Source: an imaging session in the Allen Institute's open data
# A small turn of the eye reorders what somatostatin cells prefer

For eighty seconds in this recording, a mouse watched one photograph flash on and off, and one inhibitory neuron in its visual cortex answered most of the flashes. Twice the eye jumped sideways by seven or eight degrees, and both times the neuron went quiet. When the eye came back, so did the response. The picture had not changed.

The neuron was one of five somatostatin (Sst) cells followed in this session. Four of them obeyed three rules. They needed a pattern on the screen to be detectably active. Which pictures drove them best depended on where the eye was pointing. How strongly they answered depended on arousal, mostly on its slow swings and a little on the mouse's impatient licks. The fifth cell ignored the task for an hour and then answered one moment of a film.

## The cells and the experiment

Sst cells are one of the main classes of cortical inhibitory neuron. Other work has shown that they collect excitation from surrounding pyramidal cells and return inhibition mainly to those cells' dendrites. They respond well to large stimuli, and help a pattern's surroundings suppress the response to its centre (Adesnik and colleagues, 2012). They also trade inhibition with a second class of interneuron, the VIP cells (Millman and colleagues, 2020). In the visual cortex they become more active as a stimulus grows familiar over days (Hayden and colleagues, 2021).

The five cells, called A to E here, lay 275 micrometres deep in the primary visual cortex of an adult male mouse, probably in lower layer 2/3. They carried the calcium indicator GCaMP6f, which brightens when a cell fires, and were imaged 31 times a second. Responses are given as percentage brightening. A large constant background shrinks these percentages, so the ratios between them mean more than their absolute sizes.

The head-fixed mouse saw one of eight natural pictures for a quarter of a second, every three quarters of a second. The picture repeated until it was swapped for another, and licking at the swap earned water. Licking early postponed the swap. About one flash in 25 was left out. The pictures were very familiar, having been used in 32 earlier sessions. Five minutes of grey screen came before and after the hour of task, and ten showings of a 30-second film ended the session.

The mouse caught 117 of 148 changes (79%), but it also licked on 7 of 21 sham changes and spoiled 651 of 825 trials by licking early. It sat still about 96% of the time, which makes it a good subject for separating arousal from locomotion.

## Four cells need a pattern to look at

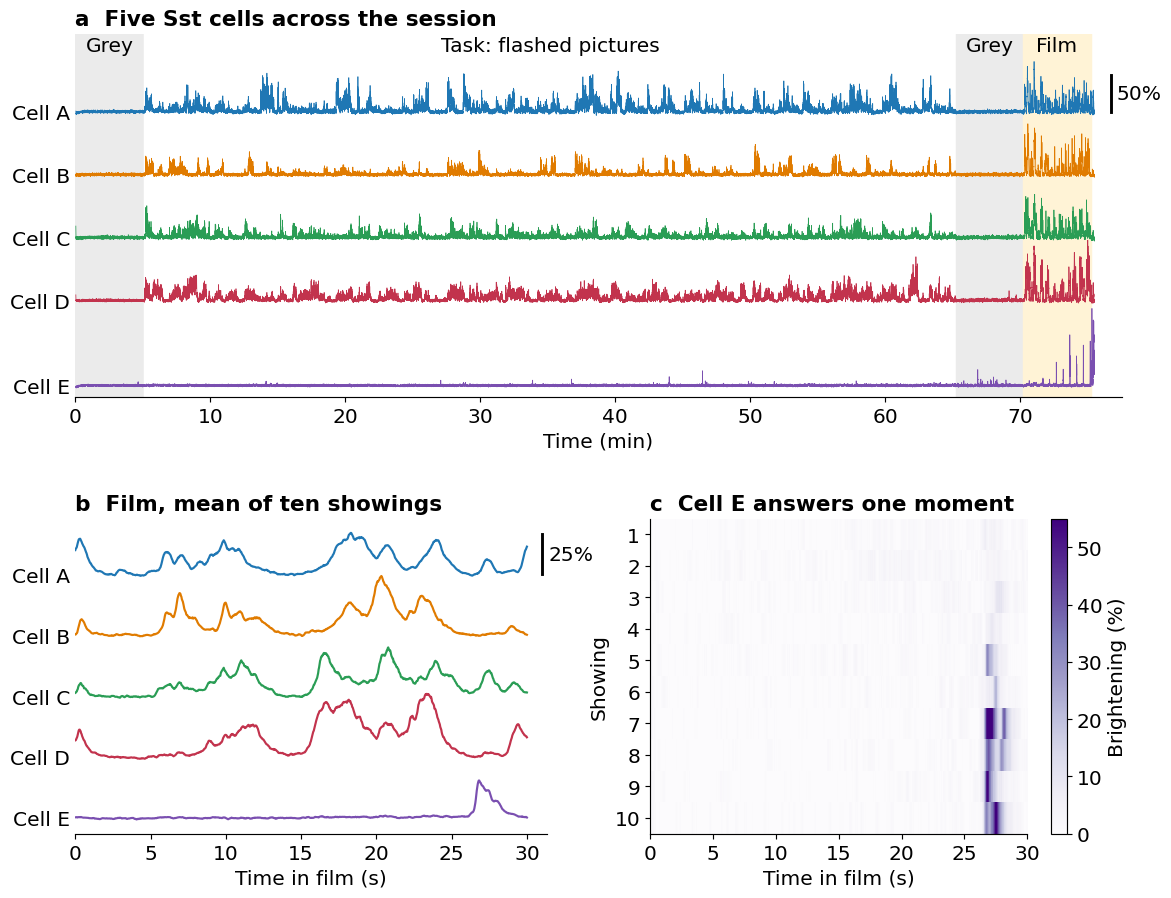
Cells A to D were almost silent in front of the grey screen (panel a). In ten minutes they produced one detectable calcium event between them, whereas each produced 412 to 743 during the task hour. Single spikes or slow, steady firing could have gone unseen. They began to brighten 60 to 90 ms after a picture appeared and reached half their peak by 110 to 130 ms. The average flash raised their fluorescence by 3 to 6%, and the largest responses exceeded 30%. These signals were their own: subtracting all the glow of the surrounding tissue left at least 73% of the response, with the same picture preferences.

Cells A, C and D answered broadly, with their best picture four to six times as effective as their worst. Cell B was choosier and barely answered two of the eight. Each of the four had a different favourite on average, although C and D had similar profiles.

The film drove them harder, to a mean of 8 to 11% against 2 to 4% across the task, but it had no grey gaps and the pupil was 17% wider. They rose and fell largely together (panel b), with correlations between pairs of 0.58 to 0.65. This fits the known wiring, though a shared stimulus alone could produce it. Cells that draw on overlapping pools of pyramidal neurons should share their busy moments, and fall silent when a blank screen leaves those pools quiet.

## The fifth cell waits for one moment

Cell E's average response to a flash was no larger than the flicker of the tissue around it, and it produced only 16 events in the task hour. Yet it was alive and visually selective. In the film it fired during one passage, about 27 seconds in, and almost nowhere else (panel c). Its film activity was unrelated to that of the other four, with correlations between −0.07 and 0.03.

This response also grew. It peaked at 4 to 10% in the first four showings and at 22 to 69% in the last six. The eye was displaced or poorly tracked in the first three showings, which may explain part of the growth. But it held nearly the same position at that moment from the fourth showing to the ninth, and the peak still rose from 9% on the fourth to 69% on the seventh. The cell's largest burst, 104%, came just after the film ended, when the contents of the screen were not logged.

Cell E may belong to another Sst subtype with a high threshold and a narrow trigger. It may not be an Sst cell at all, since this mouse line labels a few other interneurons (Hu and colleagues, 2013). Its growth could reflect rapid learning or a slow rise in excitability. These are guesses, but the cell was stirring before the film began: it produced 16 events during the second grey screen, against one during the first. An hour of near silence before eight pictures did not mean it was unresponsive.

## Preference depends on where the eye rests

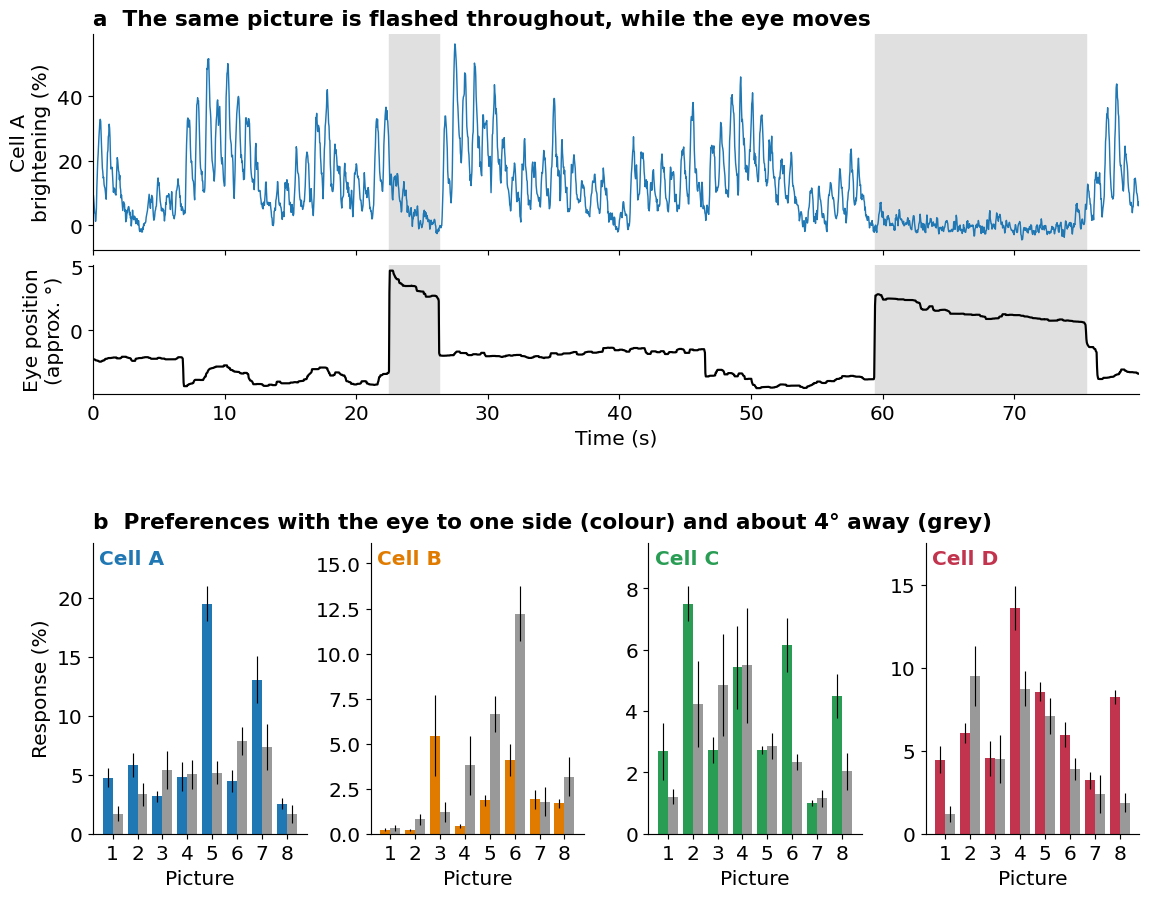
The eye made a quick sideways jump about twice a minute, typically of about 4°, and then lingered near its new position. Angles are estimated from the size of the eye and could be wrong by up to a factor of two. Panel a shows the opening example, with its two unusually large displacements shaded. The pupil also narrowed during the second, but too little to explain the silence.

Across the hour, the outer thirds of the eye's horizontal positions also lay about 4° apart, and that was enough to reorder the cells' preferences (panel b, with standard errors). Cell A's response to picture 5 fell from 19.5% on one side to 5.2% on the other. Cell B's response to the same picture went the opposite way, from 1.9% to 6.6%. Cell D lost three quarters of its response to picture 8 while gaining on picture 2. The best picture changed in all four cells, though in B, C and D the lead on one side was within the noise. A cell's eight-picture profile on one side correlated with its profile on the other at just 0.34 to 0.57. Had eye position been irrelevant, 0.84 to 0.92 would have been expected. The difference was borderline only in C.

A general change in excitability cannot easily move one cell up for one picture and down for another. The effect also survived at matched pupil sizes, and its pattern repeated between the two half-hours (correlation 0.82). At 55 eye jumps that happened while the picture stayed the same, the responses shifted on the very next flash in the predicted way (correlation 0.47; chance never exceeded 0.30).

In held-out stretches of the task, picture identity alone predicted 17% of the flash-to-flash variance in response. Adding pupil size raised this to 30%, and adding the eye's position on each picture raised it to 40%. All four cells gained, but chiefly B, which rose from 19% to 43%. Adding brain motion in place of eye position gave only 31%.

The likely mechanism is simple. When the eye turns, a different part of the photograph falls on the patch of retina that feeds the cell. The surprise is how little movement it takes, in a cell class known for pooling over space. These cells seem to retain fairly fine spatial detail, perhaps because a limited set of pyramidal inputs dominates each one, or because a firing threshold magnifies small changes in drive. Their receptive fields were not mapped, so this remains an inference.

Eye position and arousal explain only a little of the cells' slower drift. Between the first and second half-hours, picture profiles correlated at 0.54 in A, 0.88 in B, 0.14 in C and 0.80 in D. At matched eye position and pupil size, the figures were about 0.65, 0.85, 0.2 and 0.9. Cell C changed most. Its response to picture 4 fell from 8.2% to 3.2%, while its response to picture 2 rose from 3.8% to 7.9%. Cell A shifted the same way for those two pictures, which hints at a change in shared input. A slow shift in focus could also be responsible, since every cell's resting glow rose during the session.

## Arousal multiplies the response, and walking adds little

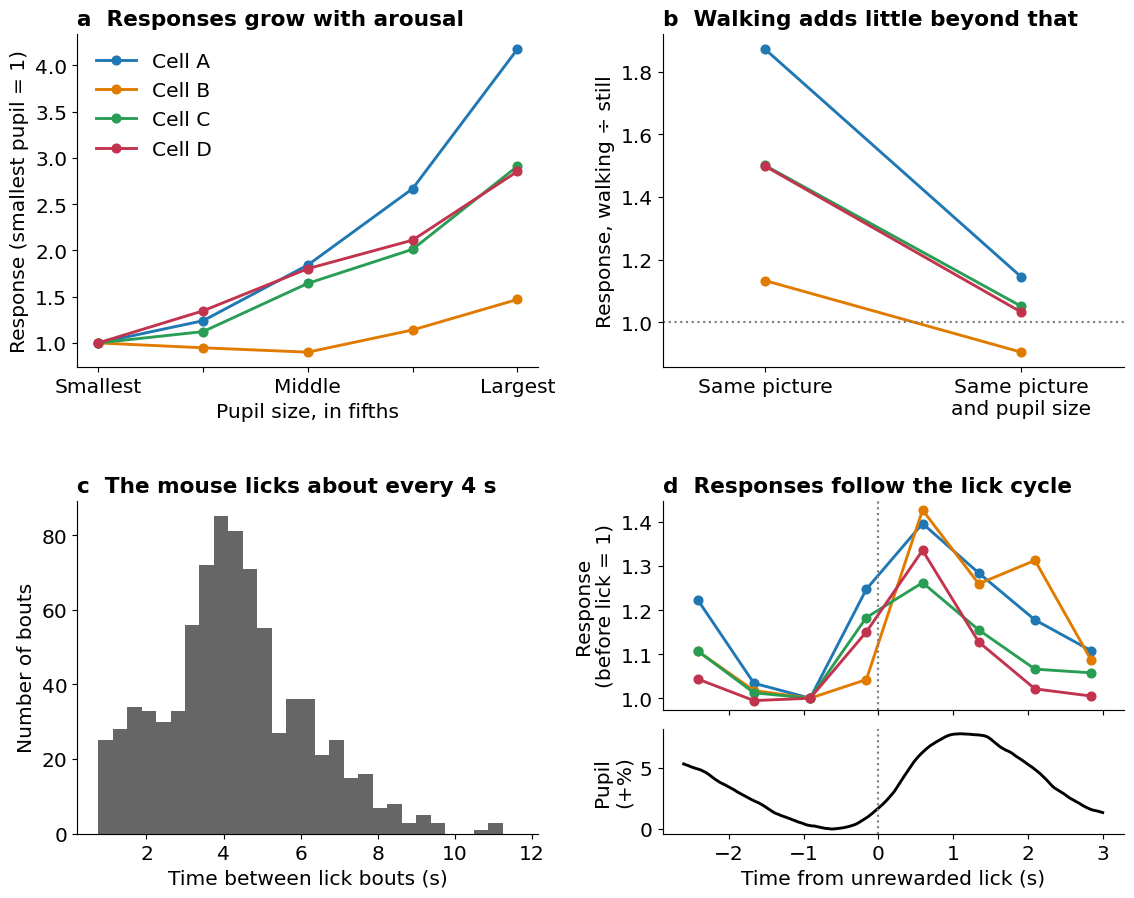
Pupil size is a common gauge of arousal. In the widest fifth of its range the pupil was about a third broader than in the narrowest fifth. Across that span, responses to the same pictures grew 4.2-fold in cell A, 1.5-fold in B and 2.9-fold in both C and D (panel a). The indicator may exaggerate these ratios relative to spiking, and the extra light admitted by a wide pupil may contribute. The effect appeared in both halves of the session, and remained when the mouse was neither walking nor licking.

Arousal mostly preserved preferences. Of the 32 pairings of cell and picture, 31 gave larger responses with a wide pupil, and the profiles at wide and narrow pupil correlated at 0.71 to 0.86. Arousal also needed something to amplify. On the grey screen, a similar dilation brightened the cells by less than 1%. That argues against tissue movement as the source of the effect.

The mouse's rare walks were slow, about 3 cm per second. Where the pupil could be measured, walking raised responses 1.9-fold in A and 1.5-fold in C and D, with no clear effect in B. Compared with still moments of equal pupil size, the increase vanished (panel b): the average ratio was 1.03, with a 95% interval of 0.84 to 1.25. Fast running was never tested.

An influential model holds that an active state excites VIP cells, which silence Sst cells. These four cells did the opposite. They agree with reports that locomotion increases Sst activity during visual stimulation, but not in darkness (Pakan and colleagues, 2016; Dipoppa and colleagues, 2018). Here that boost appeared in a mouse sitting still. Probably arousal strengthens the visual drive from pyramidal cells by more than it strengthens VIP inhibition. Neuromodulators acting directly on the Sst cells could contribute.

## A guess after a pause comes with a brief boost

This mouse seems to have played the task partly by the clock. It began 817 bouts of licking, of which 692 brought no water. The median gap was 4.2 seconds, and half of all gaps fell between 3.1 and 5.3 seconds (panel c above). It did use its eyes as well. Three to six seconds after its last lick, it responded to 87% of real changes and to about 35% of repeats.

Guesses came with a small wave of arousal. The pupil widened by about 8% from its low point, peaking just over a second after the first lick. When an unrewarded lick ended a pause of a few seconds, the Sst response to an unchanged picture was 34% larger just after it than a second before (95% interval 25 to 44%). The rise began just before the lick and faded within about three seconds (panel d). All four cells took part, and the increase was as large when the eye and wheel stayed still. Licking alone did not excite the cells, since 24 bouts in front of the grey screen produced no response.

Bouts within two seconds of the last lick brought no increase, and the average over all guesses was 20%. These ripples made up only about 1% of the variance in response, too little to give the cells a four-second rhythm.

The fast swings in response led those of the pupil by about 0.6 seconds, so extra light entering a wider pupil is unlikely to be their cause. More probably, a signal tied to the decision to act reaches both the cortex and the slower muscles of the iris. Acetylcholine and noradrenaline are candidates, but neither was measured.

Because the task delivers a change only after a pause in licking, changes tended to arrive when responses were low. Responses on the last flash before a change were 0.81 of their usual size. Ordinary flashes after equally long pauses were just as weak, at 0.75. The dip therefore needs no anticipation on the part of the cells.

## A new picture works best the second time

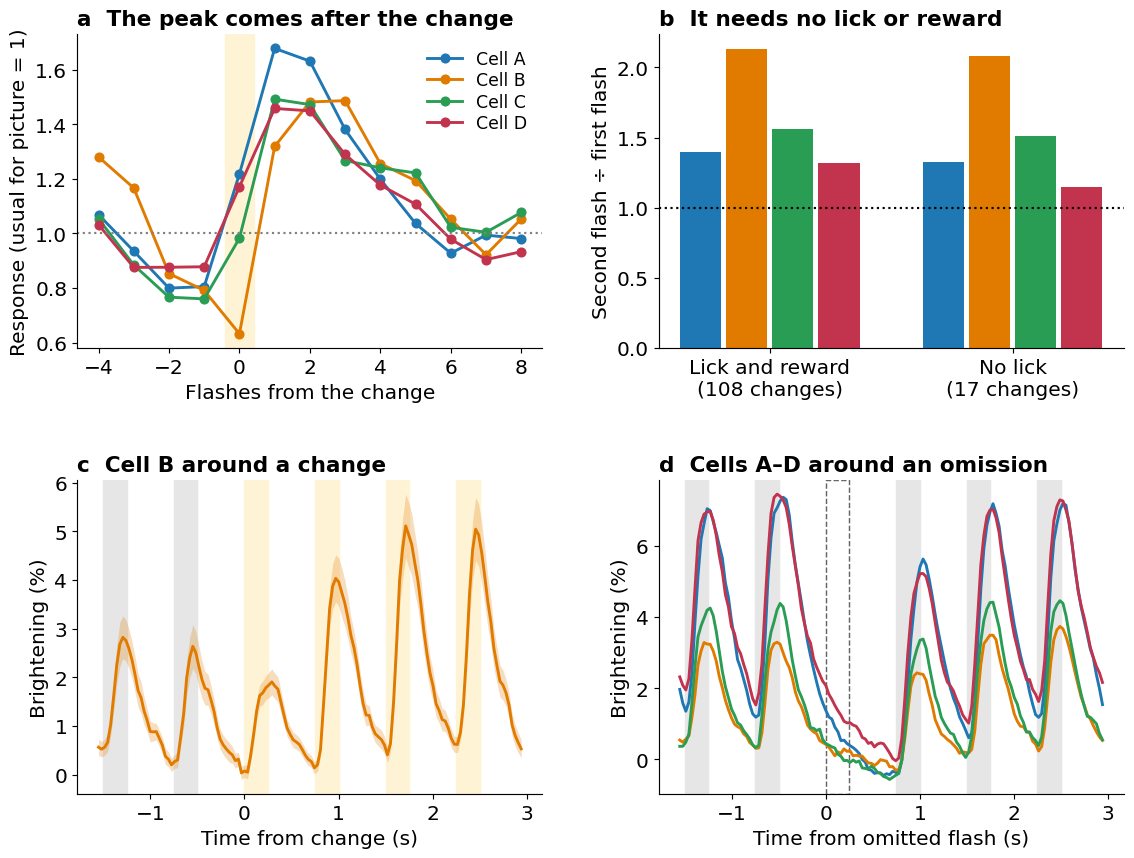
A change detector should answer the first flash of a new picture most strongly. These cells did not, although A, C and D rose out of the preceding dip (panel a). Relative to each picture's usual response, the four averaged 1.00 on the first flash, 1.49 on the second and 1.51 on the third. They were back near 1.0 by the seventh, and settled at 0.8 to 0.9 in long runs of repeats. The second flash beat the first in every cell, by factors of 1.3 to 2.1. Cell B was actually at its weakest on the change, at 0.63 of its usual response (panel c).

The mouse typically licked 0.40 seconds after a change, so it had decided well before this peak. Responses to the first flash were only slightly larger on hits than on misses (1.03 against 0.86), a difference compatible with chance.

Licking and reward do not seem necessary for the late peak. On 17 changes with no lick, the second response was still 1.52 times the first (interval 1.26 to 1.85), against 1.60 on rewarded changes (panel b). In this small sample the effect was strongest in B and within chance in D. Arousal may still contribute, because the pupil widened by 3% on these changes, against 7% on rewarded ones.

Excitatory synapses onto Sst cells are known to strengthen during rapid bursts of input (Stachniak and colleagues, 2023). A new picture recruits a fresh set of pyramidal cells, whose synapses might need one flash to be primed. It is a guess that such priming bridges the half-second gap, and a brief burst of VIP inhibition at the change would look similar. Either way, these cells reach full strength only after the flash that the mouse has to judge.

## A missing flash leaves the cells weaker

None of the cells answered the 181 omitted flashes. Cells A to D simply decayed to about their grey-screen level (panel d). A circuit that was merely tired should respond more strongly after this rest. Instead, the next response was 18% smaller than the one before the gap (interval 9 to 26%), and recovered one flash later.

The size of this loss is uncertain. It is 7%, and indistinguishable from zero, if no allowance is made for calcium still fading from the previous flash. It is 47% when judged from inferred firing events. No measure showed a rebound. A lapse in engagement is an unlikely cause, because the mouse was twice as likely to start licking on the flash after an omission as on an ordinary repeat (38% against 19%).

In this task, VIP cells are known to ramp up during omissions of familiar pictures (Garrett and colleagues, 2020). Their inhibition should be greatest just as the next picture arrives, which would account for the weak response. So would the fading of synaptic priming. Leftover calcium may also make the indicator more sensitive on ordinary flashes.

## What this session adds

These are five cells in one mouse, and they were the ones distinct enough to be picked out of a field that held other labelled cells. Their proportions say little about Sst cells in general, and neither their inputs nor their targets were recorded.

Within those limits, four of the cells changed their response to a well-learned picture severalfold with eye position or arousal, and by a fifth with the average impatient lick. Picture identity alone accounted for only about a sixth of the variation. If their output follows their calcium, Sst inhibition of nearby dendrites during this task peaks when an alert mouse sees the second or third flash of a new picture, and which cells supply it changes as the eye moves.

